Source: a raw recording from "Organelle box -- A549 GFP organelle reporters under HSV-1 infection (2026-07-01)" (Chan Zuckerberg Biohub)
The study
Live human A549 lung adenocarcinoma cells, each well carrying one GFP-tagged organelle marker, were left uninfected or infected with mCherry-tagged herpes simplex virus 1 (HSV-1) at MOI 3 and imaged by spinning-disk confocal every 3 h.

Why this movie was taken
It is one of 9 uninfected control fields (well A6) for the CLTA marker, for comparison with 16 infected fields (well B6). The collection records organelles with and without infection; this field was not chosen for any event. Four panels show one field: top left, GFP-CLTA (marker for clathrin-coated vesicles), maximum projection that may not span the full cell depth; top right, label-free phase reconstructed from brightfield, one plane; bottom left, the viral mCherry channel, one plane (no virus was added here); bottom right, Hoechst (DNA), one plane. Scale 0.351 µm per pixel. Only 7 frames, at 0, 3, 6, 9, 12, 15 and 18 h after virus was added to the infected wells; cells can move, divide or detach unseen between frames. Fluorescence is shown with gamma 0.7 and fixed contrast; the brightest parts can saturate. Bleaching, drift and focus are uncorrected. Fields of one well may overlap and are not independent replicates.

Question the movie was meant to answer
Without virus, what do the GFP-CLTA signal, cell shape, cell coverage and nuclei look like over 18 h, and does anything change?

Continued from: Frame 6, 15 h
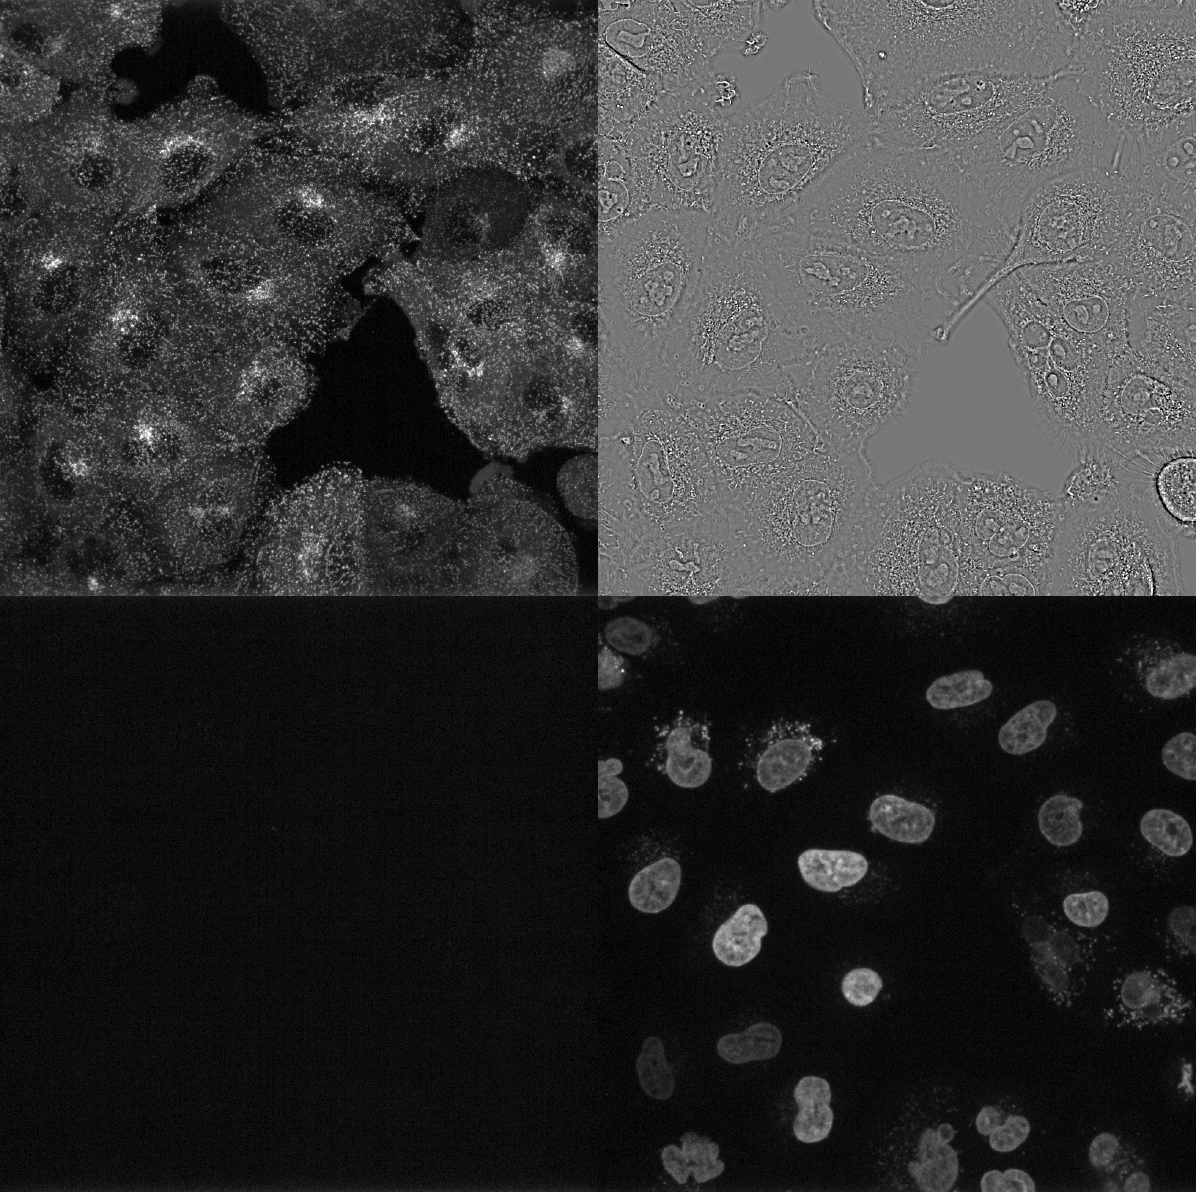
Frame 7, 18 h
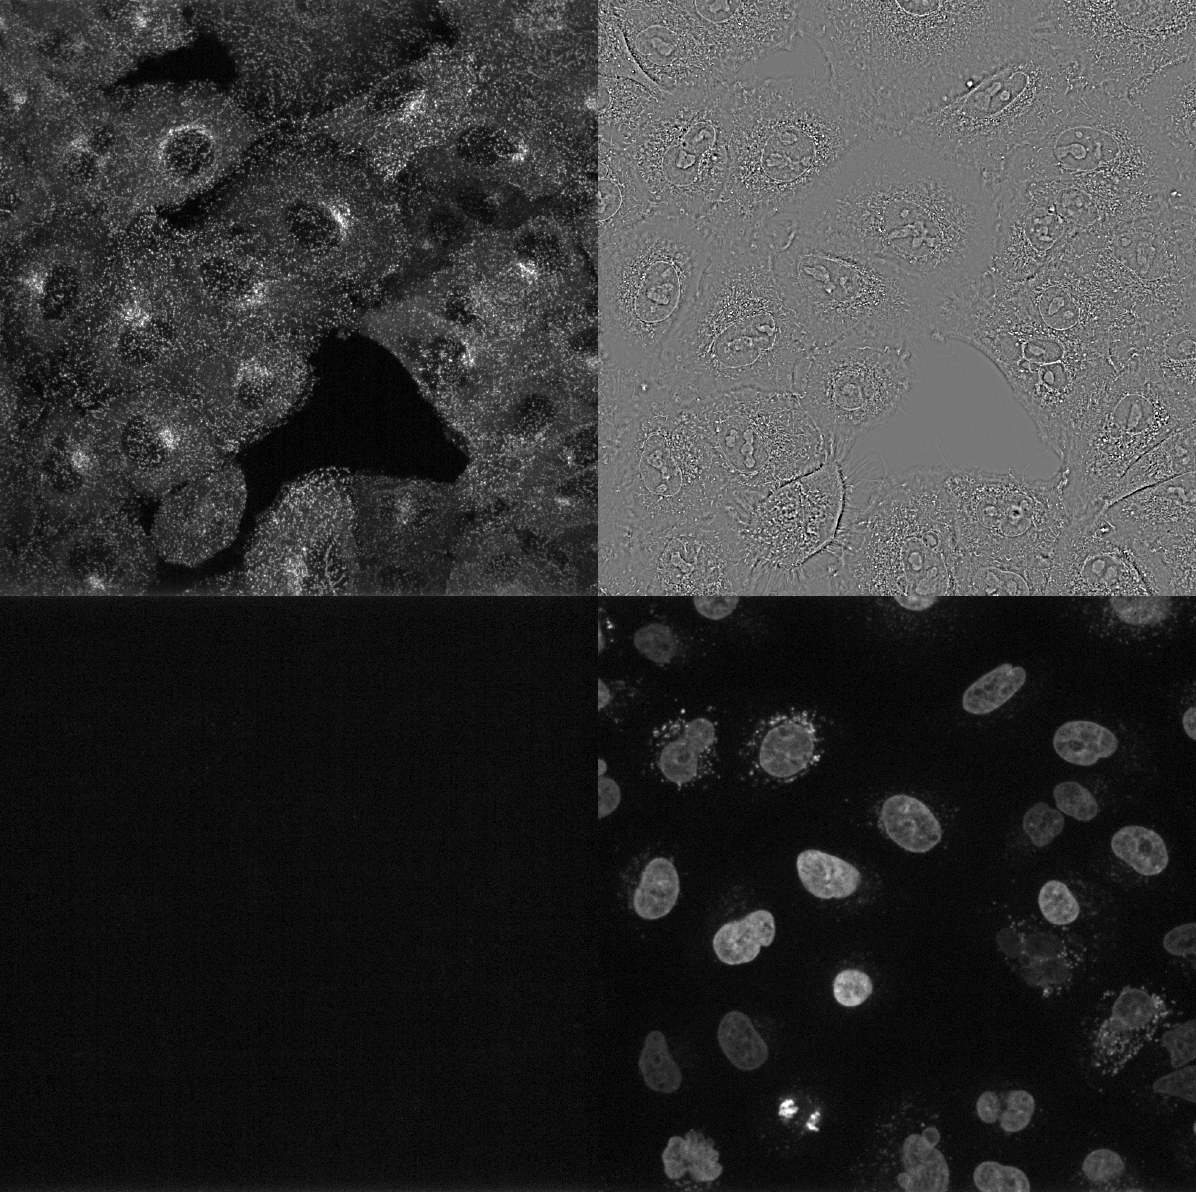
Cells continue to divide as the sheet closes its openings, still without detectable mCherry. The metaphase cell at the lower right edge has probably finished dividing: two dim nuclei now lie in flat cells with a sharp border between them. The weakly CLTA-labelled cell probably divided too, since two smaller nuclei lie close together in the weak area and its long process is gone, though a binucleate cell remains possible.

In the left island, the cell with the dumbbell-shaped nucleus has contracted onto retraction fibres. Its chromatin forms two bright clumps about 10 µm apart and its CLTA has lost the central cluster, favouring mitosis, probably anaphase. The clumps look unequal, which could mean uneven segregation or simply a tilted spindle cut by one focal plane, and early apoptosis is not excluded. The contraction exposes a little substrate and a cleft reopens in the island, even as neighbours seal the top of the central gap.

The earlier daughters have moved farther apart, each with a CLTA cluster. Over 18 h, this uninfected baseline combines persistent puncta and mostly juxtanuclear clusters with migration, division, rising coverage and pre-existing nuclear irregularity.

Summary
Uninfected A549 cells kept up membrane traffic while migrating, dividing and closing open substrate. Clathrin coats bud vesicles from the plasma membrane, trans-Golgi network and endosomes. Accordingly, GFP-CLTA marked scattered puncta and, in most spread cells, a juxtanuclear cluster that probably marks the Golgi and endosomes. Puncta persisted from 0 to 18 h, while clusters moved with their nuclei and changed shape.

Two cells probably divided between 0 and 3 h. A rounded mitotic cell at 6 h had lost its central cluster, and presumed daughters had clusters at 9 h. The cell above the gap probably divided by 12 h, giving nuclei of nearly equal Hoechst content. A probable metaphase cell appeared at 15 h and was replaced by two nuclei by 18 h. Another cell showed two chromatin clumps at 18 h. All divisions are inferred from snapshots.

One island cell crawled about 40 µm between 3 and 6 h, another about 57 µm between 9 and 15 h, and by 18 h neighbours had sealed the top of the central gap. Local openings appeared at 9, 12 and 18 h, but coverage rose in every interval.

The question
Without virus, the overall CLTA distribution stays stable, while individual cells lose their cluster in apparent mitosis (6, 15, 18 h) or rearrange it. Cells change from separated islands covering about 56% of the field at 0 h to a nearly continuous sheet at about 92% by 18 h, through spreading, migration and division. Nuclei are often lobed from the start and include occasional condensed figures. mCherry stays at background in every frame. Two other uninfected fields from this well also closed, whereas in two infected fields mCherry rose by 9 h and coverage fell from about 70% to 40%.

The movie answers clearly for distribution, coverage and nuclear appearance, but only partly for amounts and timing. Mean CLTA signal within cells fell by roughly a fifth, mostly by 6 h, but did not fall in one other uninfected field. Median nuclear Hoechst fell by about a third and also fell in two other uninfected fields; flattening, division, focus and bleaching could all contribute. The 3 h gaps hide coat turnover and most mitoses, and a few fields from single wells cannot establish infection's effect.

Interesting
1. Irregular nuclei may arise from faulty division. Two small DNA bodies accompanied a new nucleus at 3 h and probably stayed with it at 6 and 9 h, so such defects persist into interphase. The dumbbell-nucleus cell's clumps at 18 h looked unequal, but a tilted spindle could explain that. Irregularity before infection is certain; the cause is not, and Hoechst phototoxicity could contribute: the related dye SiR-Hoechst impairs chromosome segregation under imaging light (PMC10509460). Test: image chromosomes and spindles every few minutes, with and without Hoechst illumination.

2. Hoechst specks may be dye held in lysosomes. They persist beside certain nuclei and, in one upper-left cell, spread from one side (15 h) to around the nucleus (18 h) as CLTA forms a similar ring. The former isolated group, probably two cells by 15 h, has both specks and dim nuclei, suggesting sequestration. Confidence is moderate for the association, low for the cause. Test: LysoTracker, and anti-dsDNA staining to exclude cytoplasmic DNA.

3. CLTA clusters disperse in rounded mitotic cells and are present in presumed daughters within 3 h. Golgi scattering is likely, since Golgi stacks disassemble in mitosis and reform in telophase (PMC10941482), but rounding and projection could contribute. Test: fast 3D imaging with Golgi and endosome markers.

